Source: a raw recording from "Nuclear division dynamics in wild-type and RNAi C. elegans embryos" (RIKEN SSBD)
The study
A collection of 3D time-lapse DIC recordings of early C. elegans embryos, either wild type or with one gene silenced by RNAi, made to measure nuclear division dynamics. Wild-type (N2) recordings in the same format are available for comparison.

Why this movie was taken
It is one recording of the collection, of an embryo after RNAi of knl-1 (C02F5.1), a gene known from other work to encode a kinetochore protein. It was not chosen for what it shows and may be uneventful. Imaging is label-free DIC, so no marker or colour reports a molecule. The six panels are six focal planes of the same embryo, 3.5 µm apart, in reading order; a nucleus can pass from one panel to the next. Scale 0.158 µm per pixel. There are 176 frames, 40 s apart, from 0 to 116.7 min; time since fertilisation is not recorded and anterior is not marked. Each frame was shrunk and divided by its median brightness, so overall brightness cannot be compared over time. In this copy 115 frames are missing and black, leaving about 61 usable; events in the gaps cannot be seen.

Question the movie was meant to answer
How do nuclei divide in the early embryo, in timing, position and appearance, when knl-1 is silenced, and does this differ from wild type?

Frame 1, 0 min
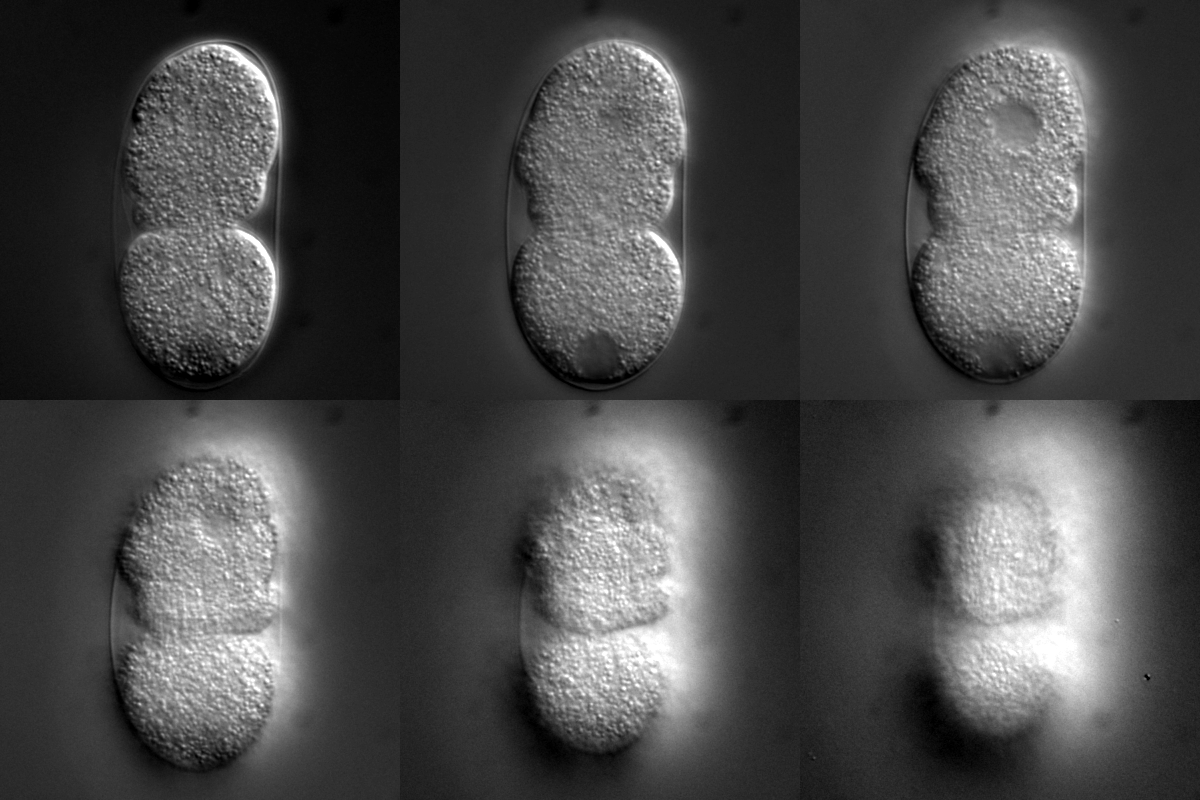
This is a one-cell *C. elegans* embryo, probably at pseudocleavage, before its first mitosis. Two clear, granule-free discs, which I read as the parental pronuclei, exclude yolk granules: one lies inside the opposite half, the other is pressed against the lower pole. The latter is probably the sperm pronucleus, which would make that pole posterior. A deep furrow rings the embryo, yet granular cytoplasm runs across it in the middle planes, so the halves are still joined. The presumed anterior half has extra cortical indentations while the posterior half is smooth, as expected when actomyosin contractility is drawn anteriorly during polarisation. Late cytokinesis is the alternative; furrow regression and meeting of the pronuclei would rule it out.

Normally the maternal pronucleus travels posteriorly along sperm-derived microtubules, the joined pair centres and rotates, and the spindle then divides the zygote unequally into AB and P1. KNL-1 is a scaffold of the outer kinetochore, recruiting the NDC-80 complex that binds spindle microtubules. In other work, its depletion leaves chromosomes poorly attached: poles separate too early, chromatin segregates badly and daughter nuclei reform abnormally. Pronuclear migration and polarity should not need kinetochores, so nothing here yet distinguishes this embryo from wild type; the first mitosis is the test.

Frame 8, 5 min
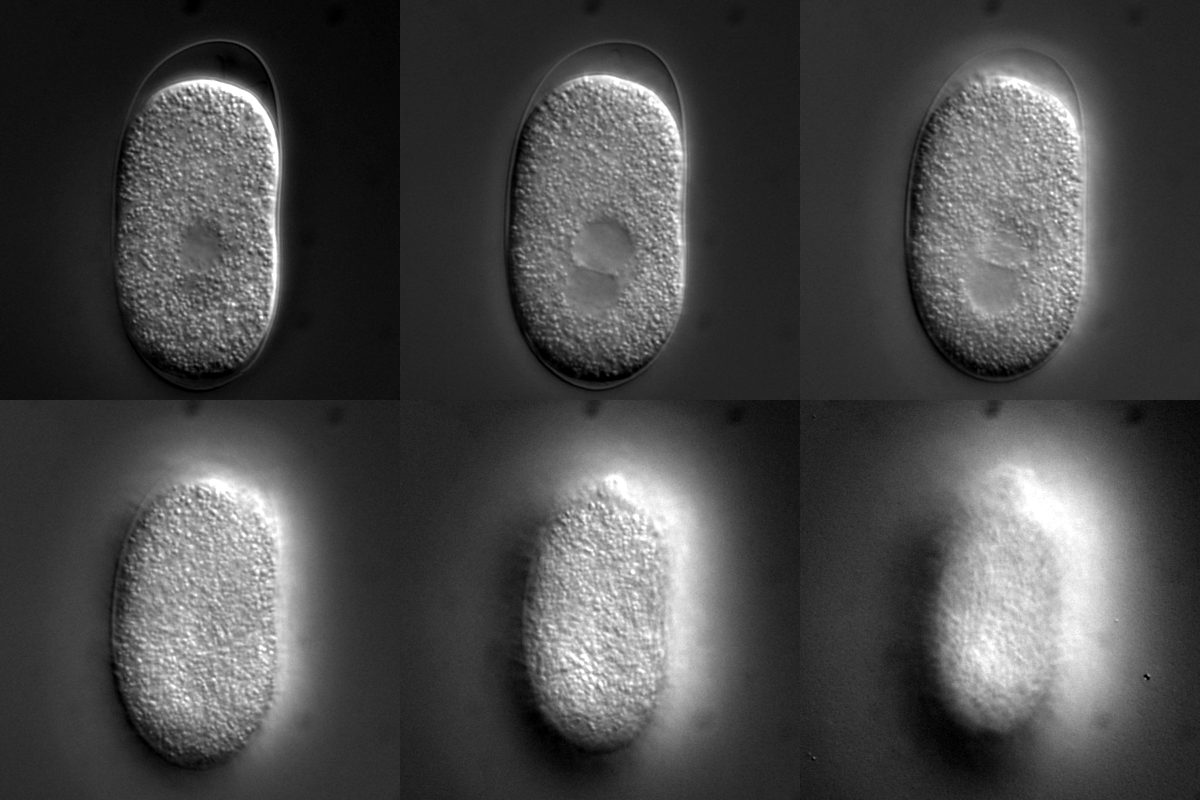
The two pronuclei have met, and the zygote is now in prophase of its first cell cycle. The furrow has relaxed into a smooth outline with no membrane between the halves, which confirms pseudocleavage and rules out late cytokinesis. The maternal pronucleus moved about 20 µm posteriorly, the sperm pronucleus about 11 µm off its pole. They now abut in the posterior half, about two-thirds of the way along the cell, as expected if dynein draws the maternal one along microtubules of the sperm asters before the pair centres. This supports the lower pole as posterior.

Both clear zones have enlarged, from about 7 to over 8 µm, probably by nuclear import and envelope growth. The sharp line between them shows that their envelopes persist, so breakdown has not occurred. The line runs roughly across the embryo; since centrosomes normally sit at the ends of this junction, the pair has probably not yet rotated onto the long axis.

The cell has also drawn back from the anterior eggshell, for a reason I cannot determine. Migration and meeting look normal, consistent with their not needing kinetochores.

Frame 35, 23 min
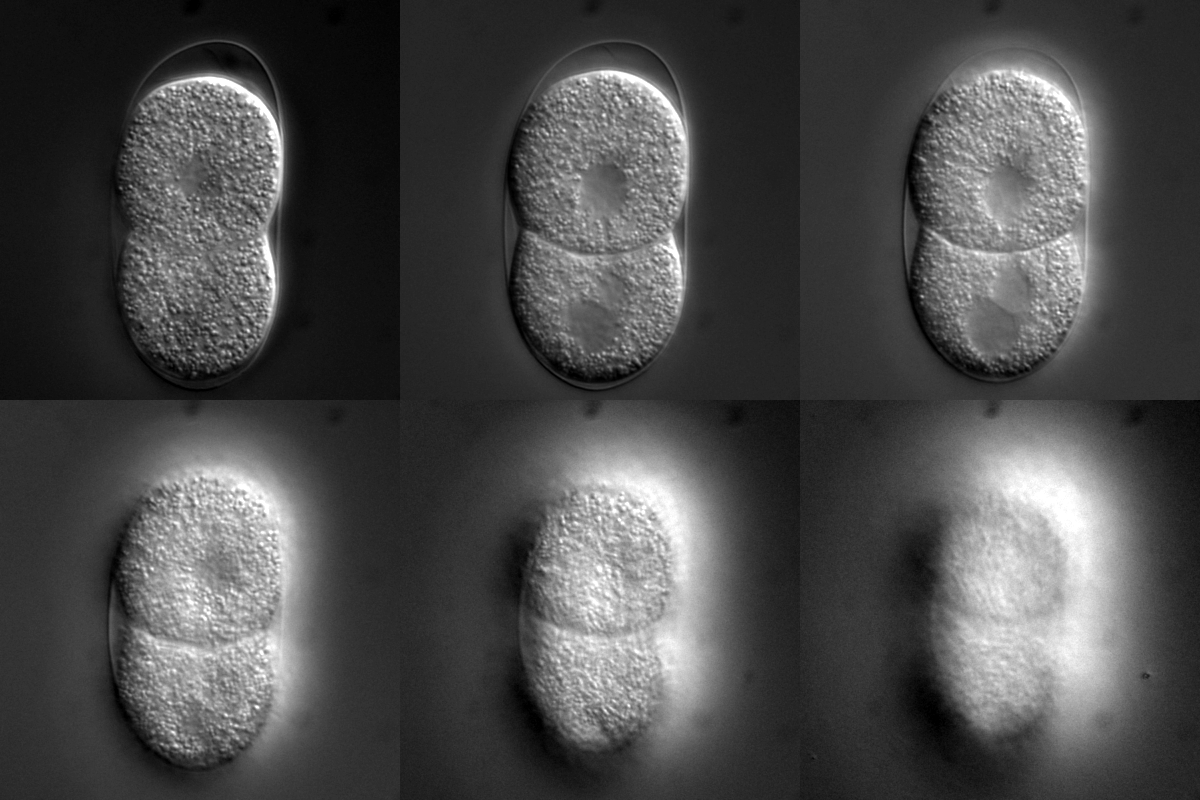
The zygote has finished its first mitosis and split unequally into AB and P1, confirming the lower pole as posterior. By 7 min the pronuclear pair had centred and turned its junction onto the long axis, and the junction was fading as the envelopes broke down. At 8.7 min the clear spindle region already spanned about 22 µm, less than 1.5 min after that junction was last visible. In a wild-type recording it spans 14–15 µm at this delay, and in control zygotes poles separate only slowly before anaphase (PMC6303103). The poles therefore probably came apart too early, as expected without KNL-1, although one frame is thin evidence. At 13 min the furrow was half closed, with the posterior aster flattened across the axis, as in normal telophase. By 16 min the membrane was complete.

Nuclear recovery looks less normal. At 16 min nuclei were reforming on both sides of the new membrane, where wild-type ones also reform, but unequally: AB had a tiny one near the membrane and P1 a larger, lopsided one. By 23 min P1 holds two adjoining clear areas, about 8 and 6 µm wide, and AB a single irregular one with a tail toward P1, where wild-type cells each hold one round nucleus. Poorly attached chromatin could have been re-enclosed in separate nuclei, though aster-cleared cytoplasm beside a nucleus could look similar. AB takes up nearly 60% of the length.

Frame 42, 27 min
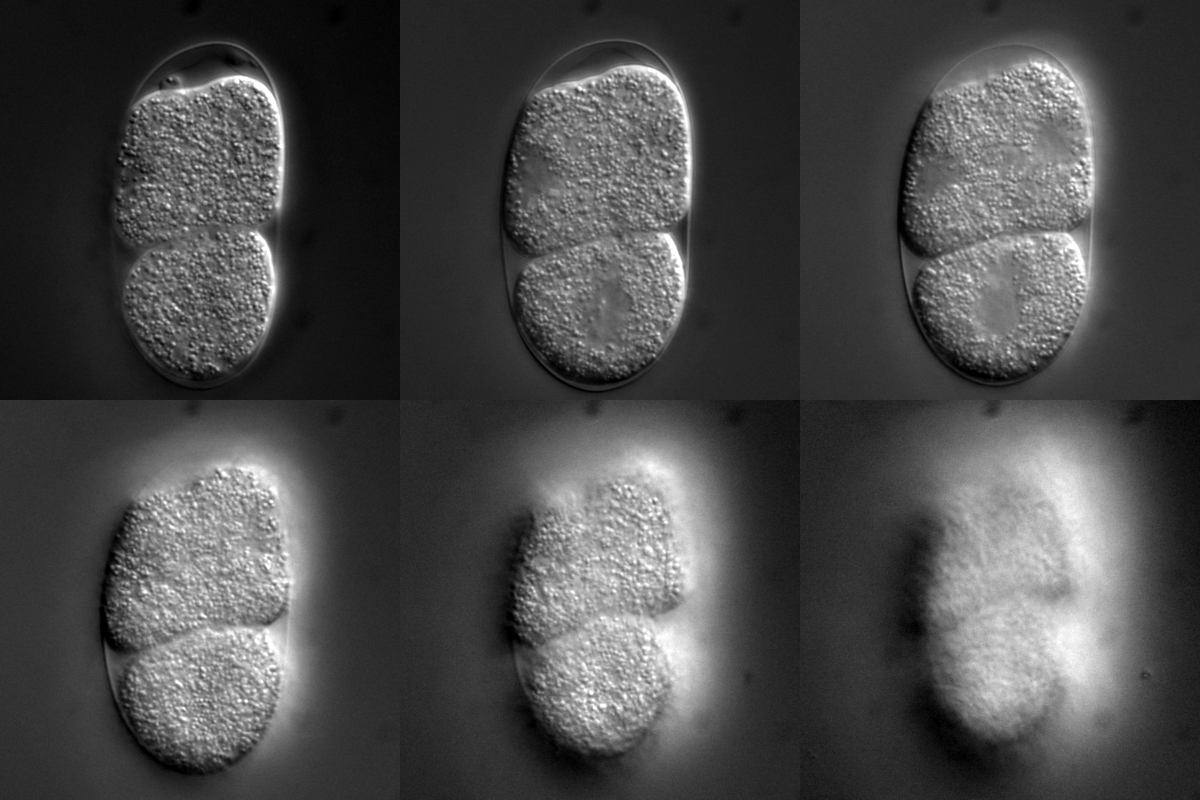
AB has gone from prophase into anaphase ahead of P1, keeping the normal order of divisions. AB's nuclear area shrank and lost its edge over 24–25 min, probably as its envelope broke down. Clear pole regions then appeared in different focal planes, so the spindle lay tilted through depth. By 27 min they sit near opposite lateral sides, across the embryo's long axis, and AB's flattened, dented anterior surface probably marks furrow onset.

P1's two clear areas came together side by side by 24 min, with a sharp boundary still visible at 25 min. This favours two separately enclosed nuclei over aster-cleared cytoplasm, and fits missegregation at the first mitosis without KNL-1. By 27 min the boundary is gone and one clear zone stretches along the long axis, suggesting envelope breakdown and spindle assembly.

The AB–P1 contact, which bowed into P1, now tilts and bows into AB, probably because P1 stiffens in mitosis while AB elongates. Chromosomes cannot be resolved, so AB's segregation remains untested.

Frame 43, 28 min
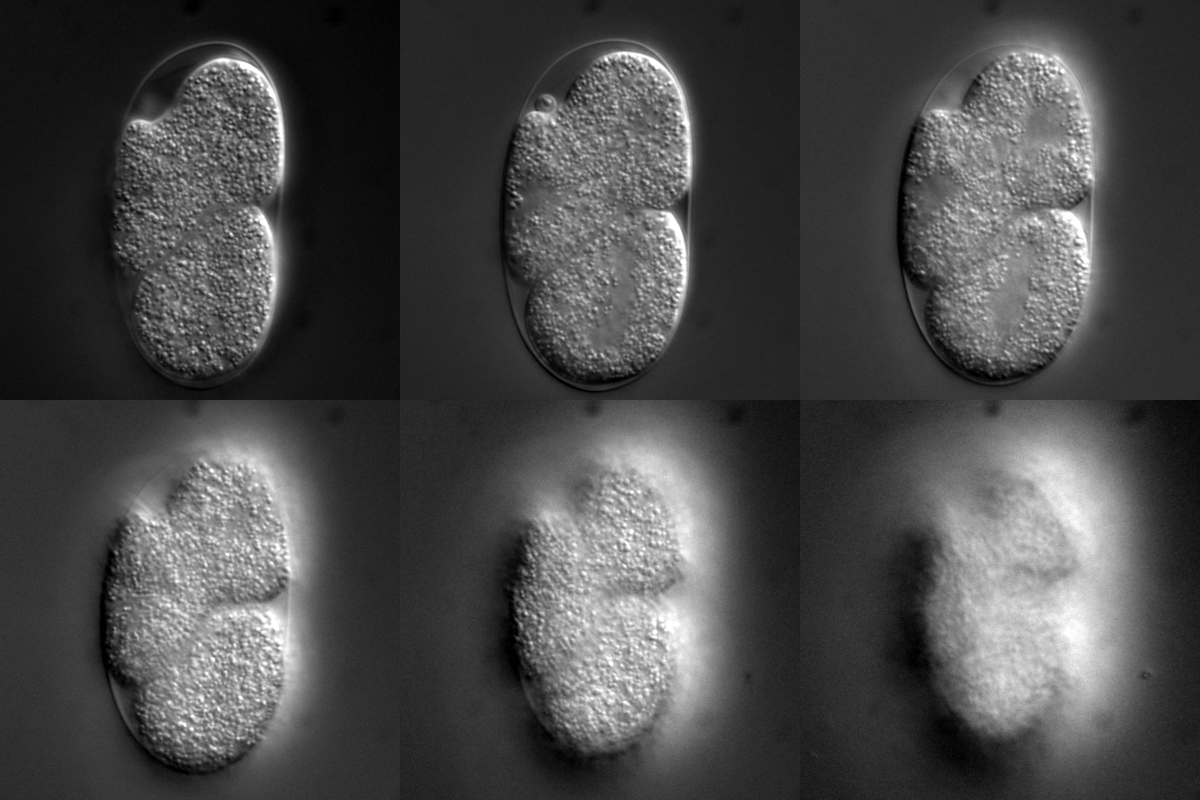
AB is now in cytokinesis, and its daughters are skewing as they separate. The anterior dent has deepened into a one-sided furrow between the two spindle poles, confirming that it marked furrow onset. A small round body in the notch is probably a polar body. No membrane yet crosses AB, so the daughters are still joined.

One daughter bulges into the anterior space while the other slides posteriorly beside P1, tilting the AB–P1 contact further. In wild type, this skew arises as the elongating transverse spindle turns inside the narrow eggshell, and sets the dorsal-ventral axis. The posterior-shifted daughter is therefore probably ABp, on the future dorsal side, with the other ABa. Kinetochore loss evidently has not blocked furrowing or skewing.

P1's clear zone has lengthened obliquely along the long axis, probably as its spindle elongates, though squeezing by ABp could contribute. P1 has no furrow. Chromosome segregation remains unresolved in both cells.

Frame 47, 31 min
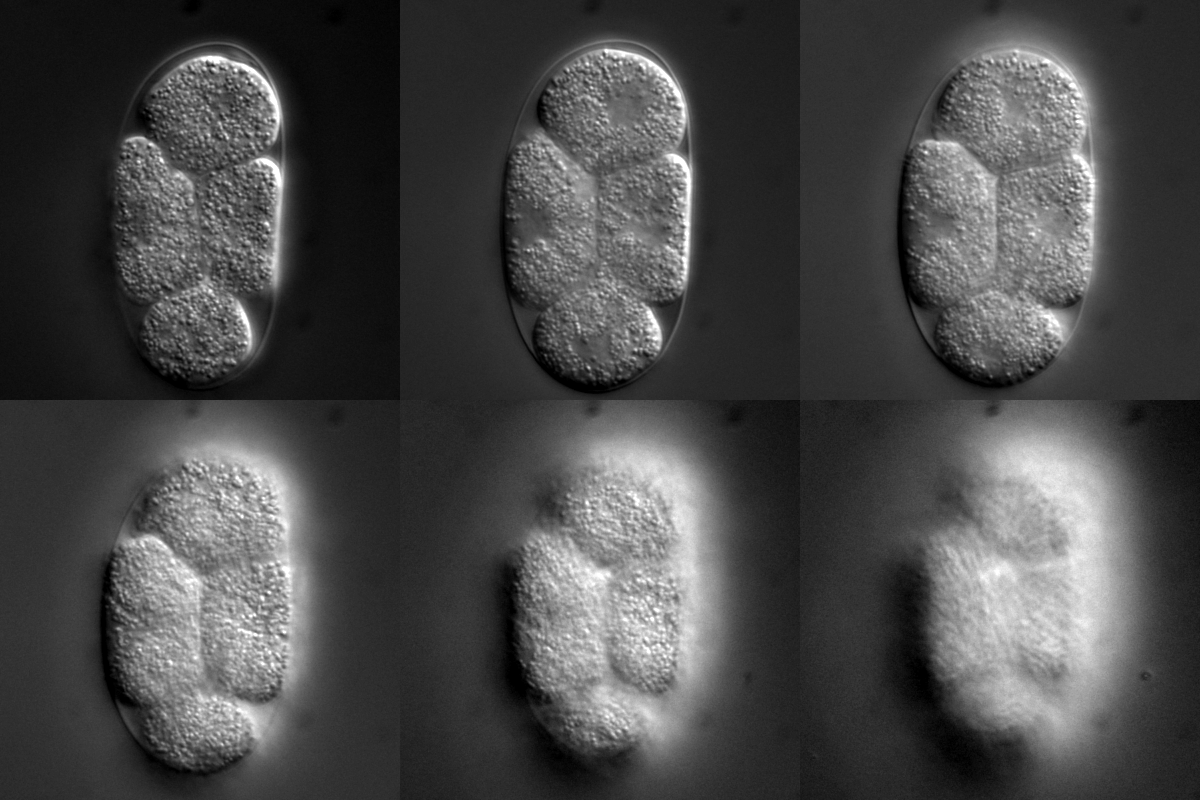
The embryo has reached the four-cell stage in a normal-looking diamond. ABa fills the anterior and P2 the posterior, while ABp (presumed dorsal) and EMS (presumed ventral) lie side by side between them. ABp and EMS share a nearly straight wall, suggesting similar pressure on both sides.

AB's furrow closed unevenly: at 29 min a boundary already separated its daughters in the deeper planes, while cytoplasm still joined them in the upper ones. P1 still lacked a furrow then, but by 31 min it had divided into a larger EMS and a smaller P2. The actual cleavage fell between frames. P1's earlier long clear zone was therefore probably its spindle, as suspected, and lineage asymmetry and division order persist despite knl-1 RNAi.

Granule-poor patches mark each daughter's probable reforming nucleus or aster, clearest in ABa, ABp and EMS. They lack sharp, round borders, but it is too soon after cytokinesis to tell missegregation from normal telophase.

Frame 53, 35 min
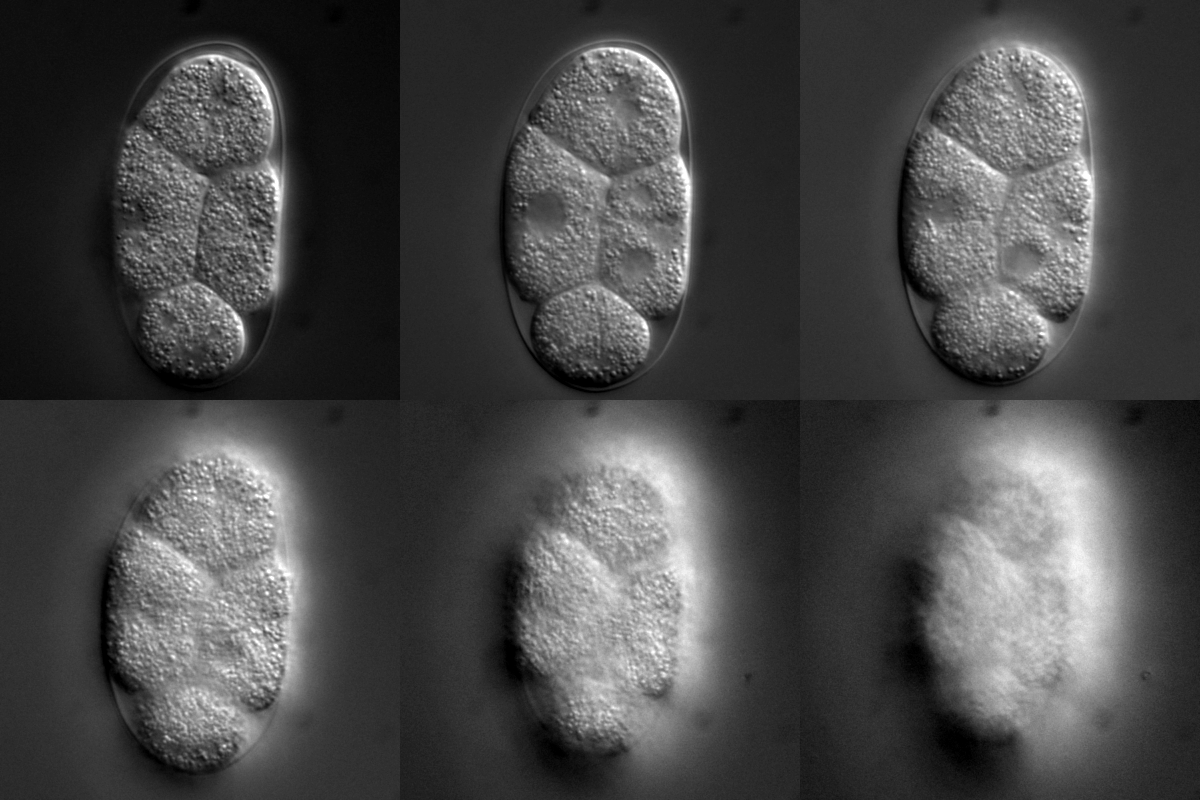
The four cells are reforming interphase nuclei and pressing into closer contact. ABp's free anterior shoulder has flattened against ABa into a long oblique wall, probably because cortical tension falls after cytokinesis while adhesion spreads the contacts. The diamond persists, and both ABp and EMS reach P2. In wild type, P2 signals to them through Notch and Wnt respectively, but those signals are not visible here.

ABp showed a clear disc beside the EMS wall at 32 min. By 35 min its most distinct clear area lies nearer the outer side, so the nucleus either moved or a second one came into view. EMS now holds a sharply bordered clear disc toward P2 and a smaller, vaguer area anterior to it. These could be separate nuclei formed from missegregated chromatin, as suspected earlier in P1, though the vaguer one could be centrosomal cytoplasm. ABa's clear area remains small and irregular.

P2 shows no clear round nucleus. A fine line along its length has no obvious identity; one frame cannot establish a new division.

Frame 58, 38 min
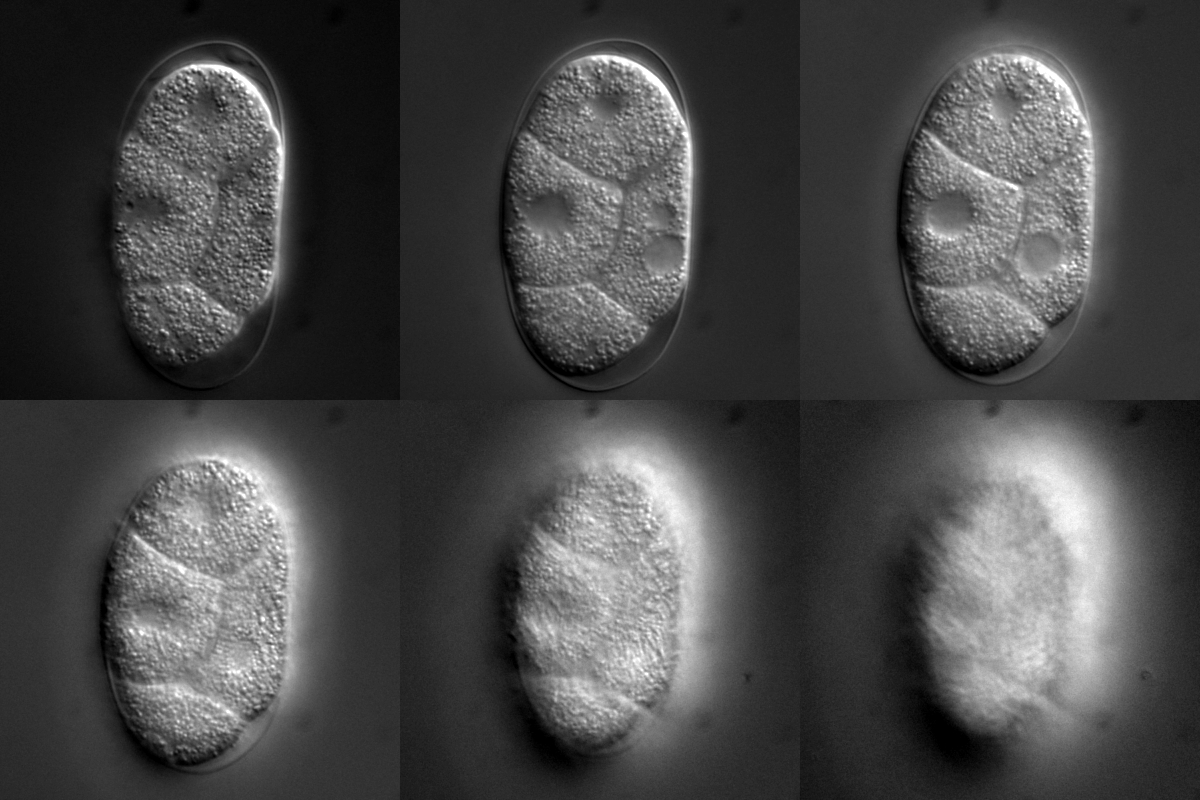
The four cells are compacting in interphase while their nuclei grow very unequally. The notches between cells have largely smoothed out, mostly by 37 min. P2 has flattened from a round cap into a broad cell pressed against ABp and EMS, opening space at the posterior eggshell. As before, spreading adhesion with a softer cortex probably drives this. The ABp–EMS wall now bows into EMS, so ABp may be the stiffer or more pressurised cell.

ABp and EMS each hold a sharp, round clear disc about 6 µm across, as expected when import swells an intact nucleus. ABa, which in wild type matches its sister ABp, has only a small, irregular clear area near the anterior pole in several planes. That mismatch suggests AB's chromatin was shared unequally, consistent with kinetochore loss. EMS's small second area has persisted anterior to its main nucleus, favouring a micronucleus, though a centrosome remains possible.

P2 still shows no nucleus, which may lie between or outside these planes. Its fine line vanished within a minute, so it was not a division.

